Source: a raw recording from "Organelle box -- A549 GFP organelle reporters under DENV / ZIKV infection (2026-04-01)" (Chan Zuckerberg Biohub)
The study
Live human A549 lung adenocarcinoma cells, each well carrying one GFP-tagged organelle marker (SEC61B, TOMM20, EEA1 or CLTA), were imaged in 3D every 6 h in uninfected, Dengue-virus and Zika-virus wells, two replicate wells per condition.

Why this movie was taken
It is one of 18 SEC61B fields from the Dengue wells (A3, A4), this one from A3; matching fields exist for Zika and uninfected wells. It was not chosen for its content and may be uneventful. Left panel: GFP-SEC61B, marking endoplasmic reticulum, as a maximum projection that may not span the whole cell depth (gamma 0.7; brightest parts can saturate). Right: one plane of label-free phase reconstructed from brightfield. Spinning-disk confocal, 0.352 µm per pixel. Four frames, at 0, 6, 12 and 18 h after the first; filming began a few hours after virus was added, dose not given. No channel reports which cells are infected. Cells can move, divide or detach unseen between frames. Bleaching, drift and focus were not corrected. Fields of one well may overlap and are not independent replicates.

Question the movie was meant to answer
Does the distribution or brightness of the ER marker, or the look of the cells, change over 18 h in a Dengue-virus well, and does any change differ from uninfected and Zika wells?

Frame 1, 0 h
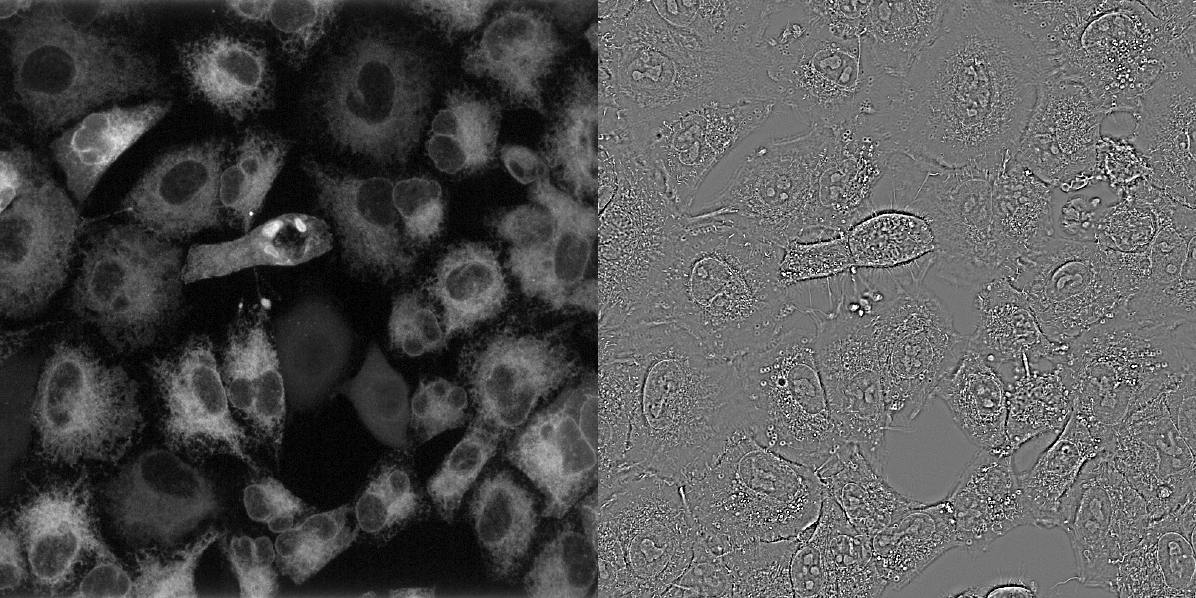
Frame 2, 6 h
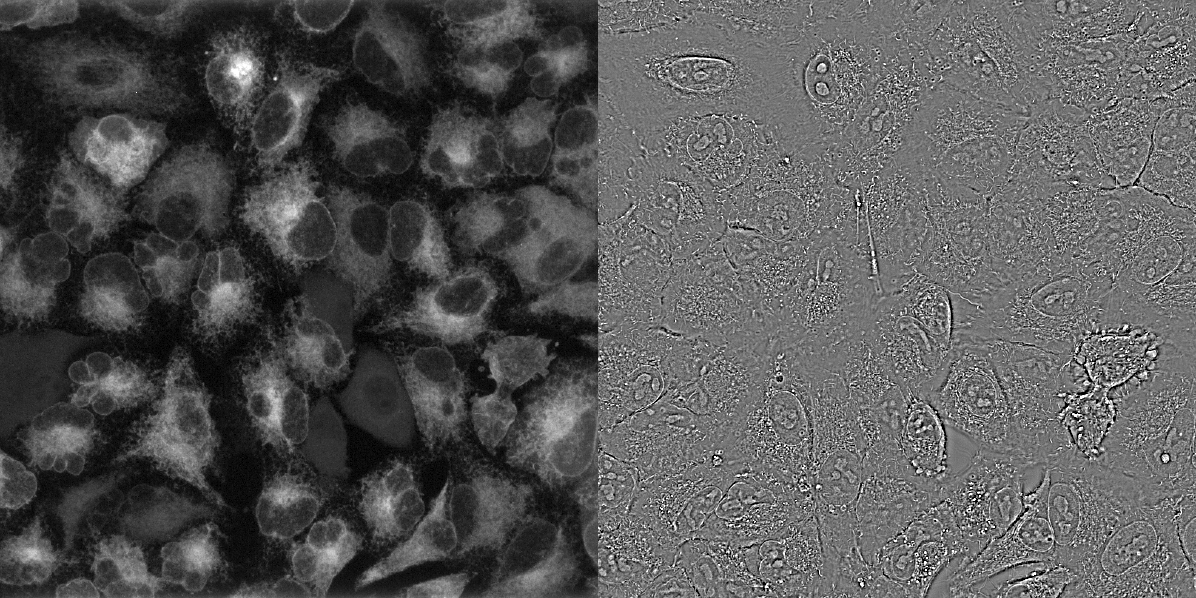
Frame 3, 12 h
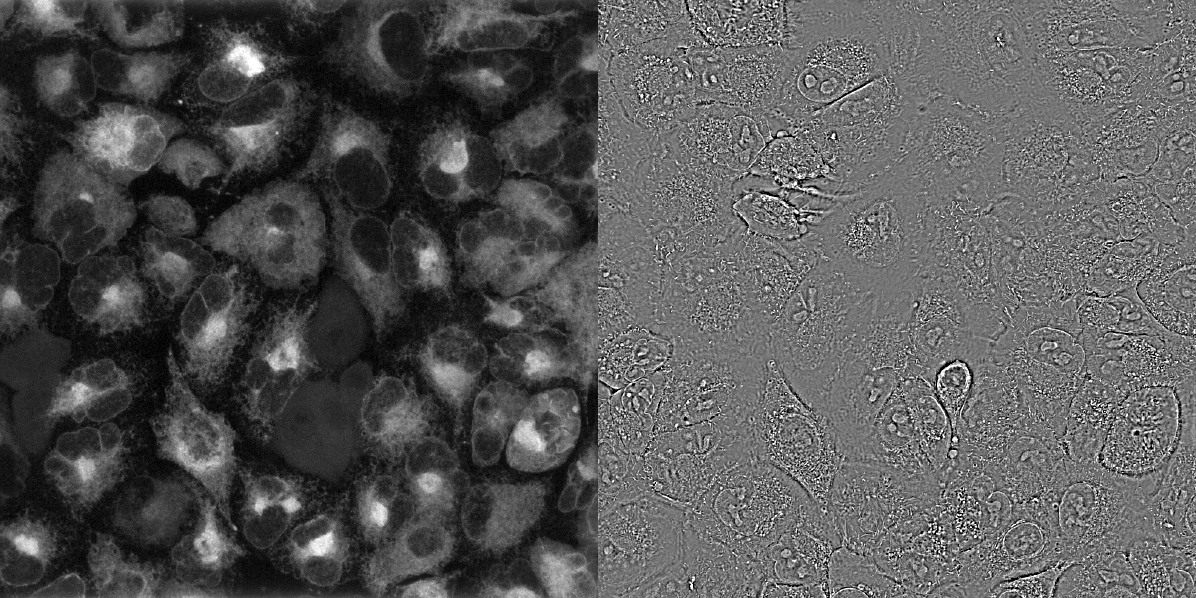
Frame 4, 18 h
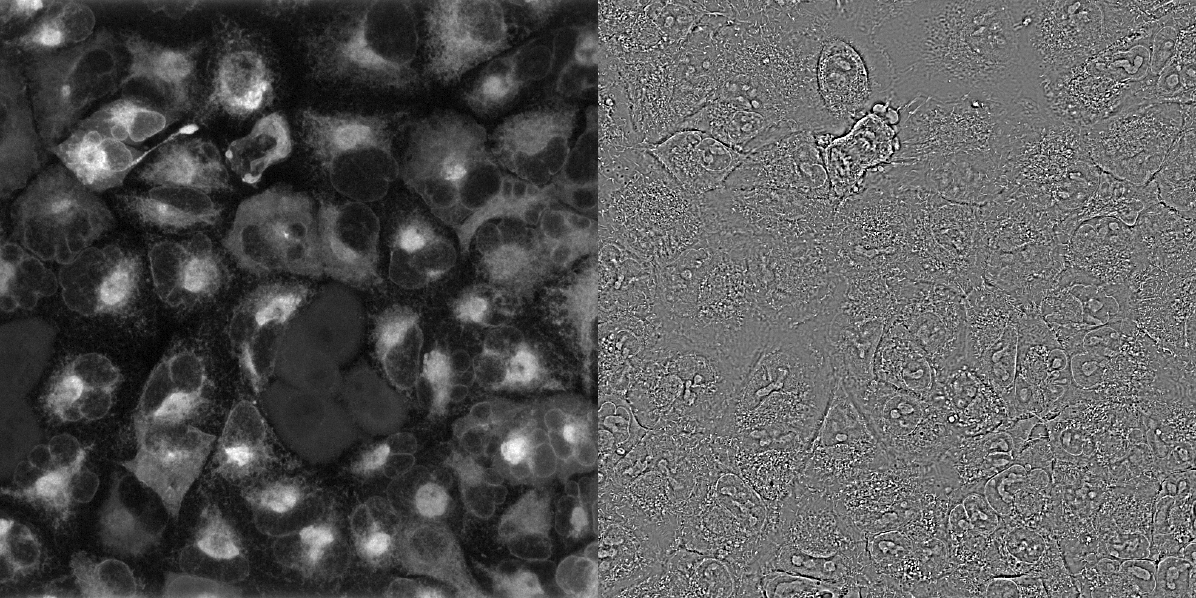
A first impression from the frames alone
ER gathers from a soft juxtanuclear mass into a sharply bounded one, mainly between 6 and 12 h, then levels off. Seen: soft-edged masses at 6 h become intense, well-bounded patches at 12 h in many cells at once, and at 18 h the state persists with little further concentration. Earlier notes measured spots at 14, 20, 36 and 40, and a similar rise in the second Dengue well but not in two uninfected fields. Known: flaviviruses replicate on ER and can gather it beside the nucleus. Inference: a step followed by a plateau looks more like a near-synchronous transition of cell state, such as one round of infection reaching a set stage, than a slow drift. With four time points the sharpness of the step is uncertain. Tagged SEC61B may also favour stacked ER (OSER-like) that the virus only amplifies.

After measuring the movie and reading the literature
Dengue wells: ER packs tightly beside the nucleus
In one field from each of two Dengue-virus wells, but not in fields from two uninfected wells, about half the cells ended with their membrane network packed into a small bright mass beside the nucleus, much as published work on flavivirus replication sites describes; whether this happens as one sudden, shared step is not shown.

No channel shows infection, and inactivated virus, untagged ER, raw depth stacks and finer time steps are missing. What causes the change, and whether it is abrupt, cannot be tested here.

What is seen is clear. In the main Dengue field the ER begins as a spread mesh, many cells show a soft thickening beside the nucleus at 6 h, and by 12 h many have a small, bright, bordered mass. Objects whose peak ER exceeds four times their own median number 3/39, 7/47, 21/46 and 26/47. The second Dengue well gives 0/22, 2/25, 12/31 and 19/42. Uninfected wells give 1/285 over all times. So about half the cells, not most, pass a cut that uninfected cells almost never pass; a looser cut passes 34/47 but also up to 11/31 uninfected. Counts shift with the segmentation cut, down to 9/46 in the main field, while the order of conditions holds.

Mean ER signal stays flat while the main field's masses shrink from 75 to 51 µm² at 6-12 h, which suggests packing more than brightening. Crowding fails as an explanation: an equally confluent uninfected field had no masses above 2.6 times local ER against 33. The maximum projection could exaggerate thick regions, but smooth marker-negative cells in the same field stay flat, and uninfected cells projected the same way lack the masses. Zika fields show it in a minority, 4/33 and 10/47 at 18 h, with dose and pace unknown.

The proposed step, plateau and synchrony are weaker. In the main field edge sharpening is concentrated at 6-12 h, yet the median ratio cannot tell a step from a steady climb. In the second Dengue well change starts by 6 h, edges tend to sharpen further after 12 h and the mass's share of ER grows; linked objects there show no significant 6-12 h rise (p=0.41), and linking is weak. Variation between cells widens. Staggered infections sampled every 6 h would look like this.

The best explanation, by inference, is formation of perinuclear flavivirus replication compartments. The record reports no such result and I found no paper. The nearest paper opened, PMC10754076, already shows ER concentrating into dense perinuclear compartments with viral proteins and dsRNA in live Zika-infected cells, and states it for Dengue. Live Dengue ER kinetics, Dengue ER rearrangement at 12 h and a Sec61β-GFP crescent with Zika are also in print. What remains is a controlled example in A549 with SEC61B. Imaging every 15-30 min with a viral reporter would settle the timing.

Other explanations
1. Crowding or time in culture. Against: uninfected A1 and A2 grow denser (ER-covered area 0.38 to 0.59 and 0.54 to 0.76) without strict-score masses. About 0.03.

2. OSER from tagged SEC61B alone. Against: 1/285 uninfected objects with the same tag. An amplifying role is untested; small-tag Sec61β overexpression is reported to bundle ER (PMC6019657, abstract only). Sole cause 0.02; contributor about 0.2.

3. Focus, saturation, display or maximum projection. Fixed contrast, little saturation and unchanged uninfected fields argue against. Projection adds thickness near the nucleus and could exaggerate a mass. In the same field smooth marker-negative cells stay flat at 12 and 18 h, max/median 1.11-1.24 over seven detections, though these are a few flat cells, selected for smoothness, of unknown infection state. About 0.03.

4. General stress or inflammatory response in virus wells, without replication in each cell. Not testable here. About 0.07.

5. Rounding. Against: at 12 h most cells look spread in phase (judged by eye, not counted). Minor contribution.

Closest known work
PMC10754076 (opened), nearest: live super-resolution imaging of ZIKV-infected HeLa shows ER concentrating into large, bright, dense perinuclear 'main replication compartments' with viral NS proteins and dsRNA, in more than 80% of infected cells at 32 hpi, rising rapidly from 16 hpi. The text says DENV also does this (supplementary Figure S2B-E, not viewable). Same: dense perinuclear ER mass forming over hours. Differs: HeLa, another ER marker, ZIKV kinetics, viral markers present.

PMC9640912 (opened): live U2OS with DENV; protease reporter from about 8 hpi, half-maximal at about 14 hpi, perinuclear ER signal rising. Differs: intensity, not compactness; the reporter rise is described as linear, no step.

PMC7708840 (opened): Sec61β-GFP in ZIKV-infected U87 fixed at 48 h shows a dense crescent overlapping dsRNA. Differs: virus, cell, single time.

PMC3366941 (opened): DENV-2 ER rearrangement and enlargement at 12 h p.i. in fixed 2fTGH cells and MEFs, with E and NS3. Differs: fixed, other markers.

PMC6019657 (not opened; abstract): Sec61β and ER bundling.

Left as new: SEC61B compactness time course in A549 with Dengue beside uninfected and Zika wells; no new mechanism.

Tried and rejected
- Whole-field brightening: rejected, mean ER level flat.
- Crowding: rejected with the A2 control.
- Saturation, drift, display: rejected. Projection and thickness: unlikely, not excluded.
- Plateau: holds only at strict cuts in A3; A4 goes on changing.
- Step in median ratio: confidence limits include zero in both Dengue fields.
- Block shift of all cells: distributions widen.
- Constant share of ER in the mass: holds in A3 (0.265-0.287), not in A4 (0.232, 0.251, 0.214, 0.293), so I no longer claim it for both.
- Automated linking: weak, since shifted controls link 17 against 29 objects in A3 at 6-12 h. A few objects fall back below 4: 3/13 in A3 and 2/8 in A4 at 12-18 h.
- Fixed-box thickness control: three hand-placed boxes were partly on marker-positive cells and gave mixed values (1.22-5.65), so they are not used.
- P values treat objects as units; there are only two wells per condition, and many comparisons were made without correction.

